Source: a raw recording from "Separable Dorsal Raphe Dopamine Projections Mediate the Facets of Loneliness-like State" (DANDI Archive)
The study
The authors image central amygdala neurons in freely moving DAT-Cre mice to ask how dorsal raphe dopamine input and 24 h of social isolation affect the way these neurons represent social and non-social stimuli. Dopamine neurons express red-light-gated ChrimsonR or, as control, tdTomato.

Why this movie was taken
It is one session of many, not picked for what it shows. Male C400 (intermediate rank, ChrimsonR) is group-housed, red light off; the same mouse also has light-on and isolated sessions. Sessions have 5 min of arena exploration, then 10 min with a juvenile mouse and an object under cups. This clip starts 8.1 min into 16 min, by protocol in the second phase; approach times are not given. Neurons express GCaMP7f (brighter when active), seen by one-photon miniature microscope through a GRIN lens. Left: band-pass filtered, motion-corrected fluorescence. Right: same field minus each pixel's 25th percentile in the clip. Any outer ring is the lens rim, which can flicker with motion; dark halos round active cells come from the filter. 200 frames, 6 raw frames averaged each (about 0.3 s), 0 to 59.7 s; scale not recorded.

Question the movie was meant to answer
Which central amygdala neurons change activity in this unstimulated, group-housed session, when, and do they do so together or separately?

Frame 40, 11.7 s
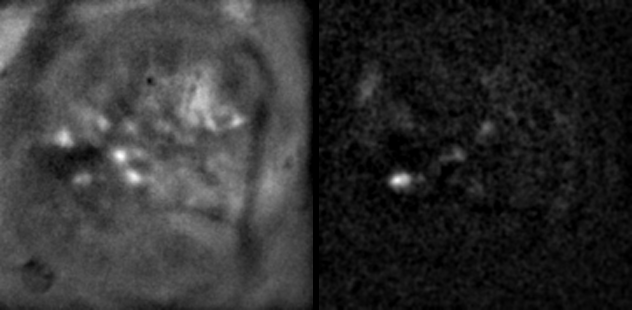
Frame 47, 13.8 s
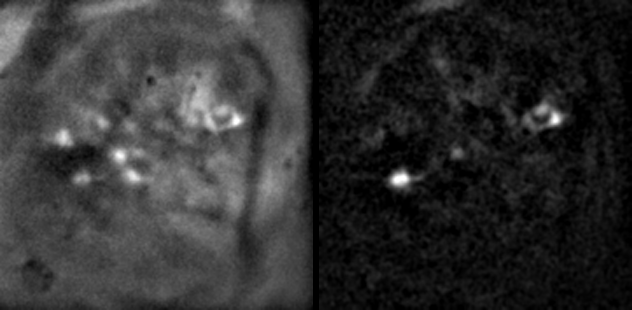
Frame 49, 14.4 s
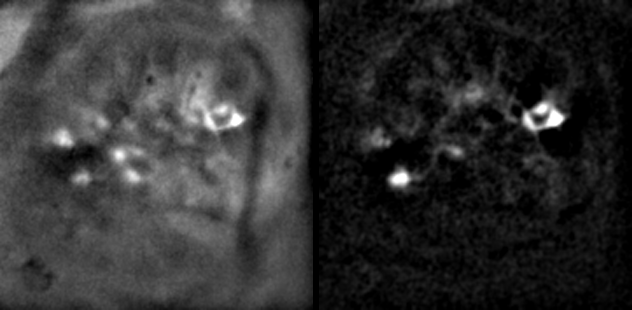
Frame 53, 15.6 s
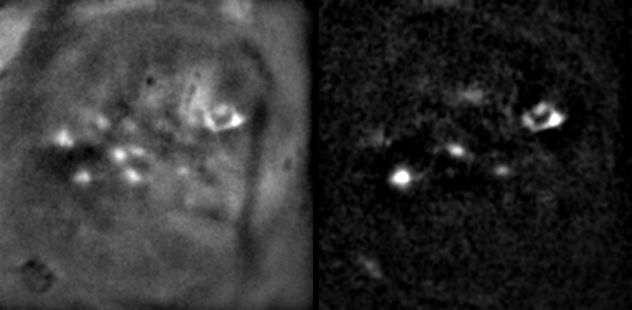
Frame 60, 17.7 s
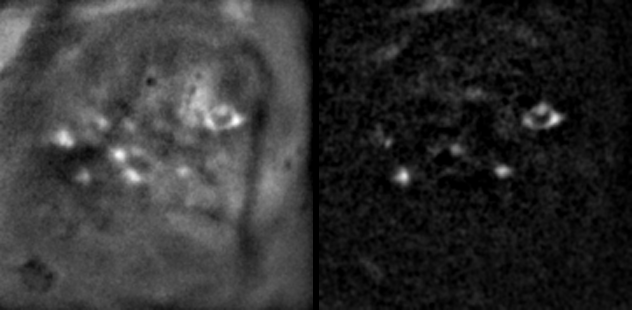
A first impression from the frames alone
One field-wide, staggered activation amid mostly solitary firing. Five sites begin rising between 13.5 and 14.4 s and peak between 14.1 and 15.0 s. Earlier analysis found so many close onsets in only about 1-3% of random time shifts. The order is not a travelling front: the ring, across the field from the first neuron, rises before the sources lying between them. That fits a common input or release from inhibition better than neighbour-to-neighbour spread. In a largely GABAergic nucleus, joint excitation is worth explaining. The cause is unknown, and a behavioural event such as contact with the juvenile or object is only a guess.

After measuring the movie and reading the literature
A brief joint brightening of central amygdala neurons
In one minute of recording from a freely moving mouse, five of six well-separated bright spots in the central amygdala began brightening within about one second, more than chance predicts, and one of four other testable clips (the same mouse with red light) held a similar event, but the cause is untested.

What caused the event is untested: behaviour, head movement, light-pulse times and the full session were not available. What is seen is a joint rise in one clip. Under one rule fixed for every movie, 5 of 6 well-separated sites in this clip begin to brighten within 1.2 s around 13.5-14.4 s (circular-shift p=0.0003). Subtracting each site's surround leaves 4 of 6 in that window (p=0.017), so the coincidence is not only shared haze, though haze contributes. The named sites peak at 14.4-15.0 s; the fourth neuron follows at 15.6 s and is not part of the onset. Without the event the rest of the clip shows no excess, although a smaller population rise at 41 s exceeds its null.

Several measurements cut against a clean reading. Of 26 bright spots outside the named sites, 19 stay level but 7 change by 3.6-7.9 sigma. A far-field focus proxy shifts near onset, and my optical model was too insensitive to rule movement out. Lateral motion was ordinary, and rises of 14-50 units decaying over seconds, with later independent histories, are hard to make optically. Six-frame averaging blurs order but cannot align separate cells.

The first reader's ordering is not resolved. The diffuse source starts in the ring's frame, and the companion starts before the ring but half-rises later. A slow front from the ring is unlikely; rapid spread is not excluded. Shared input or disinhibition is my preferred inference, and the data cannot separate them.

It repeats clearly in 1 of 4 testable other clips: the same mouse with red light, 3 of 4 sites at 9.6 s (p=0.006-0.015). A second moment there, about 20.4 s, has only 1 of 4 strict sites. C395 and C408 show none, the isolated session has two strict sites and is uninformative, and C401 has no usable cells. So it is shown in one mouse only. With the ring masked, the two clips' events are each other's best-matching moments (r about 0.5), which might mean a recurring group or only fixed neuropil; the match also tracks activity level.

The passages I read of the source analyse single-cell responses and do not report joint activation. The nearest paper I opened, PMC6703899, already reports modestly correlated central amygdala neurons in awake control mice (0.10). What remains new is the timing of one joint onset and a tentative cross-session pattern: a small, measured example of a known kind.

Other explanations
1. Fast local spread or shared processes. For: ring parts touch, processes visible at 25 s, 0.3 s frames. Against: sites over 150 px apart, no ring-distance trend. From the first neuron farther sites tend to be earlier (rho -0.65, p=0.058). About 12%.
2. Brain movement or axial shift. For: focus proxy shifts at the event; 7 of 26 non-site bright spots change; streaks and a top-edge blob join in; a recurring pattern across sessions is also what optics would give; my optical model is insensitive. Against: ordinary lateral motion, 19 of 26 spots still, 14-50 unit rises decaying over seconds with peaks spread over 0.6 s. About 6% as whole cause; quite possible for the faint diffuse part.
3. Shared out-of-focus or neuropil fluorescence. For: diffuse source and streaks; one-photon depth mixing. Against: onsets survive surround subtraction, at reduced count (4 of 6 in 1.2 s, p=0.017). About 8% as whole cause.
4. Chance. p=0.0003-0.017; sites and window were chosen knowing of the event, though each movie's test takes its own maximum over time. About 6%.
5. Light-evoked events in the red-light clip: no 5 s rhythm (1.89, maximum 2.84 at 6.1 s), pulse times unknown, so not excluded there. The main clip has light off.
6. Filter halos make dark surrounds and do not create joint brightening.
PROCESSING: averaging six frames sets 0.3 s resolution and blurs the order, but cannot align onsets across sites. The 25th-percentile subtraction is constant in time per pixel and was not relied on (left panel used). The one-minute excerpt limits rate and recurrence estimates. The authors' filter and motion correction could alter shared background; uncorrected raw data were not available.

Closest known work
Nearest opened: PMC6703899, miniscope imaging of CeA GABAergic neurons. Same: positive pairwise correlation in awake control mice (0.10 in active wake); mine averages 0.123 over 26 seeds not all independent, with a differently corrected measure. It also reports high synchrony (0.37) in odour-induced cataplexy of narcoleptic mice. Differs: state-averaged correlations, VGAT-Cre cells, no single joint onset timed in a social arena in the passages read. What is left as new: the timing of one joint onset (5 of 6 sites in 1.2 s) and a possible cross-session pattern in one mouse.
PMC12316461 (source, opened): same data, single-cell responses only in passages read.
PMC6411154 (keyword passages): CeA imaging under diazepam; no joint-onset result in those passages.
PMC8202083 and PMC12614800: titles and abstract openings only.

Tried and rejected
Whole-frame phase correlation suggested a 0.4 px jump; away from active cells it was absent at onset. Whole-field focus coefficient dips with ring activity and is probably contaminated; the far-field version still shifts. 5 s light rhythm: none. Two clear events in the red-light clip: narrowed to one, since only 1 of 4 strict sites joins at 20.4 s. 'All landmarks still': rejected, 7 of 26 move. The isolated-session match (frames 57-58, 129; r 0.32-0.46) is not counted, as there is no clear co-onset. The first multi-movie script stopped at C401 because no seed passed.

